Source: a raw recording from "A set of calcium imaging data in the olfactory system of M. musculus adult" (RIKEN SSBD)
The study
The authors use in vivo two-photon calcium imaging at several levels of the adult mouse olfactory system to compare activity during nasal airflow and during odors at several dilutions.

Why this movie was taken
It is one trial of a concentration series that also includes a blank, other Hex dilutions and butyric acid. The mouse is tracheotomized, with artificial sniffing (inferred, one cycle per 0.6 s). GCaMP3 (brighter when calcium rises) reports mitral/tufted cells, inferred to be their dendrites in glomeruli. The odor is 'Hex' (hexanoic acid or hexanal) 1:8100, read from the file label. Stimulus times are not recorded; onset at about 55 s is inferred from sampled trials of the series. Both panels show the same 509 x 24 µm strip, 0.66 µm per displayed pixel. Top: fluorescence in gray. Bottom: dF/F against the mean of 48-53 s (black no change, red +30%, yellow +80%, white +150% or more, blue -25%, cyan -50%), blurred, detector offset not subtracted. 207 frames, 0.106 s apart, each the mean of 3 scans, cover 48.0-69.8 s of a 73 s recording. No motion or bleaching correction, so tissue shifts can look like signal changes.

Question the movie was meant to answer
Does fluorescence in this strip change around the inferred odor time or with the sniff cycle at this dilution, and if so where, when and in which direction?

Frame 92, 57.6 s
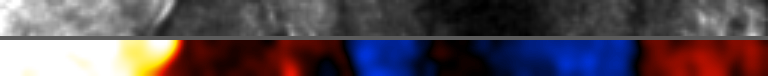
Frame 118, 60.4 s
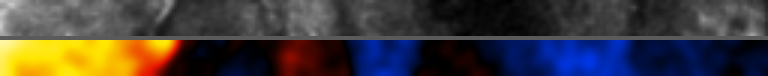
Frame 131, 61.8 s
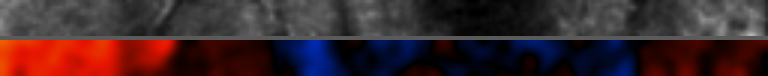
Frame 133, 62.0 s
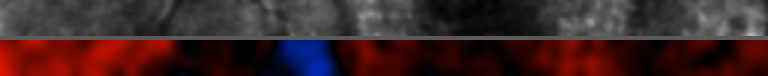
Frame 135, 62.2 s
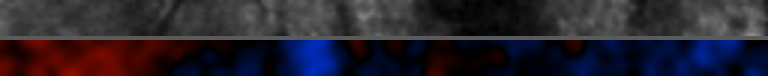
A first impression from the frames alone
The partner's suppression appears when the odor seems to end, about 4 s after its own large response is over. Frames and notes: the partner is back near its mean by 57.6 s and keeps small sniff peaks of about 8-10% to 60.3 s. It drops to 10-18% below the mean only at about 61.7 s, as the end glomerulus begins its fast decay and the other two suppressed patches recover. Suppression that simply followed the burst should have shown from about 58 s. Inference: its axons or tufts were already adapted or inhibited during odor, and weak remaining Hex drive hid this. Removing Hex would then expose tufts without their usual airflow drive, which is part of the baseline. A true offset-triggered inhibition is the alternative. The notes report a similar excitation, suppression and overshoot sequence at 1:900, but not whether the suppression there is timed to odor offset.

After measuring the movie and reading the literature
Glomerulus dips below baseline when odor ends
In one mouse, an odor-responsive spot in the olfactory bulb settles close to its resting level while the odor is still on, then falls about 20% below rest and nearly loses its sniff rhythm for about two seconds around the time the odor appears to end, in both hexanoic-type odor trials examined.

What cannot be tested comes first: there are no valve times, no varied odor duration and no axon signal, so odor offset is inferred and the mechanism is open.

The mitral/tufted tuft signal in the partner glomerulus behaves much as the first reader described. At Hex 1:8100 it bursts above +100% just after 55 s, is about +5% by 58.2 s, stays near that until about 60.6 s, then drops to about -20% between 61.4 and 63.5 s before overshooting. The trough is 9 SD below its own sniff-averaged baseline and the step is five times the largest baseline step. It fills the glomerulus, and tissue on its left does not share it.

In 2 of 2 Hex trials the partner's half-drop falls within about 0.3 s of odor-off changes in the end, near and far patches. Butyric acid is weaker: at 1:300 the dip is smaller and 0.7 s later than the far patch; at 1:900 it is no deeper than the blank's late low point. The blank has no dip at 61.8-63 s. Onsets differ by only about 0.2 s between trials, so a fixed delay is not formally excluded.

The rhythm adds something. In 2 of 2 Hex trials the plateau's sniff peaks come 83 [70, 96] and 67 [56, 80] degrees late relative to the airflow rhythm, nearly vanish in the trough, and return close to their original phase; the blank shows no shift. The quiet plateau is thus probably not rest. The best reading, an inference at about 50%, is that airflow drive is already lost during odor, weak Hex drive fills in, and odor removal exposes the gap.

Several measurements do not help this. In butyric acid the rhythm is weak during odor with a mean of only -3%, so lost rhythm alone does not explain -20%; and its phase changes sign with background subtraction. The end glomerulus loses its rhythm lastingly after only 1 of 2 Hex trials. Offset-triggered inhibition fits both Hex trials, and the late Bua 1:300 dip follows the near patch's rise.

Suppression of excited glomeruli after offset with rebound of suppressed ones is already reported for mouse mitral/tufted glomeruli (PMC13066794), which favors circuit inhibition. What remains is the near-baseline plateau with a shifted rhythm. The probable source paper, which may plot this trial, could not be read. All data: one mouse, one strip, one trial per condition.

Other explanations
1. True offset-triggered inhibition, including from neighbors released from suppression, about 33%. For: the near patch rises to +10 and +18% as the partner falls in 2 of 2 Hex trials, and in Bua 1:300 it rises (62.3 s) near the partner's late drop (62.5 s), which follows the neighbor better than the far patch's decay (61.8 s). Against: Bua 1:900, but its dip is not above the blank, so this carries little weight. Not excluded. 
2. Fixed-delay undershoot from onset, about 12%. All trials start within about 0.2 s of each other (end half-rise 55.1-55.3 s) and seem equally long, so timing alone cannot separate it. Against: flat plateau, then a step, and 2 of 2 Hex trials coincide with other patches' offset. Bua 1:300 drops about 1 s later after the same onset, against one fixed delay across odors. 
3. Scattered light from the end glomerulus masking earlier suppression, <3%: intervening tissue falls 0.003 gray units versus 0.078. 
4. Movement, bleaching or display, <2%. 
5. Valve or air-pressure change, <5%: the blank has events at about 55 s (partner peaks near +55% in single frames, about +30% on average) and about 61.3 s (far patch recovers), but no partner dip there.

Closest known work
Nearest: PMC13066794 (opened): mouse mitral/tufted glomerular dendrites, GCaMP6f. ON-responding glomeruli are suppressed after offset and odor-suppressed glomeruli rebound. Same: both halves of what is seen here, same compartment. It favors release of odor-evoked inhibition and says that simple sensory adaptation cannot explain all of it, which counts against the first reader's adaptation account. Left as new: one glomerulus near baseline late in odor that dips only at apparent offset, with loss and phase shift of its sniff rhythm; not found in the passages read. 
PMC8059884 (opened): suppressive mitral/tufted calcium signals usually go with reduced glutamate input, receptor-neuron adaptation being one named cause; scored mainly during odor. 
PMC3578271 (opened): juxtaglomerular OFF excitation, verified by varying odor duration; a possible source of offset inhibition, different cells. 
PMC4219419 (opened): tufted cells phasic then weaker tonic, no 'off' responses in almost 1000 external tufted cell-odor pairs; mitral cells occasionally have them. 
PMC3027679 (opened): airflow alone patterns mitral/tufted cells in rat. PMC7378796 (opened): sniff-locking of OSN terminals and mitral/tufted cells. PMC6397952 (opened): mitral/tufted cells sensitive to concentration increments or decrements. PMC3610170 (opened): odor habituation; changes at offset can come from sniff bursts, unlike the fixed rhythm here. PMC8127944 and PMC11908152 (opened): nothing closer in the passages seen. PMC5719977 (opened): no match to the words searched.

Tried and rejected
Burst-tail undershoot: plateau flat in the main movie before the step. Scattered light: intervening tissue does not fall. Motion: sub-pixel shifts only. Duplicate frames, saturation: none that matter. Bleed from the end glomerulus as source of the shifted rhythm: opposite phase sign, and subtracting adjacent tissue leaves +73 and +66 degrees. Withdrawn from my first draft: that butyric acid repeats the dip in 2 of 2; that Bua 1:900 argues against lateral inhibition; that offset coincidence holds in every odor trial (Bua 1:300 is 0.7 s late). Excerpting and averaging: 3-scan averaging to 0.106 s gives about 5.7 frames per sniff, enough for a 0.6 s rhythm, and cannot make a 2 s dip in one glomerulus; the 48-53 s reference sets the zero, and main-movie baseline drifts by about -2.6% by 53-55 s, too little to matter; smoothing blurs drop times by up to about 0.3 s; unsubtracted detector offset makes the % dip an underestimate if positive. Not pursued: a large late rise (+90-145%) after butyric acid.

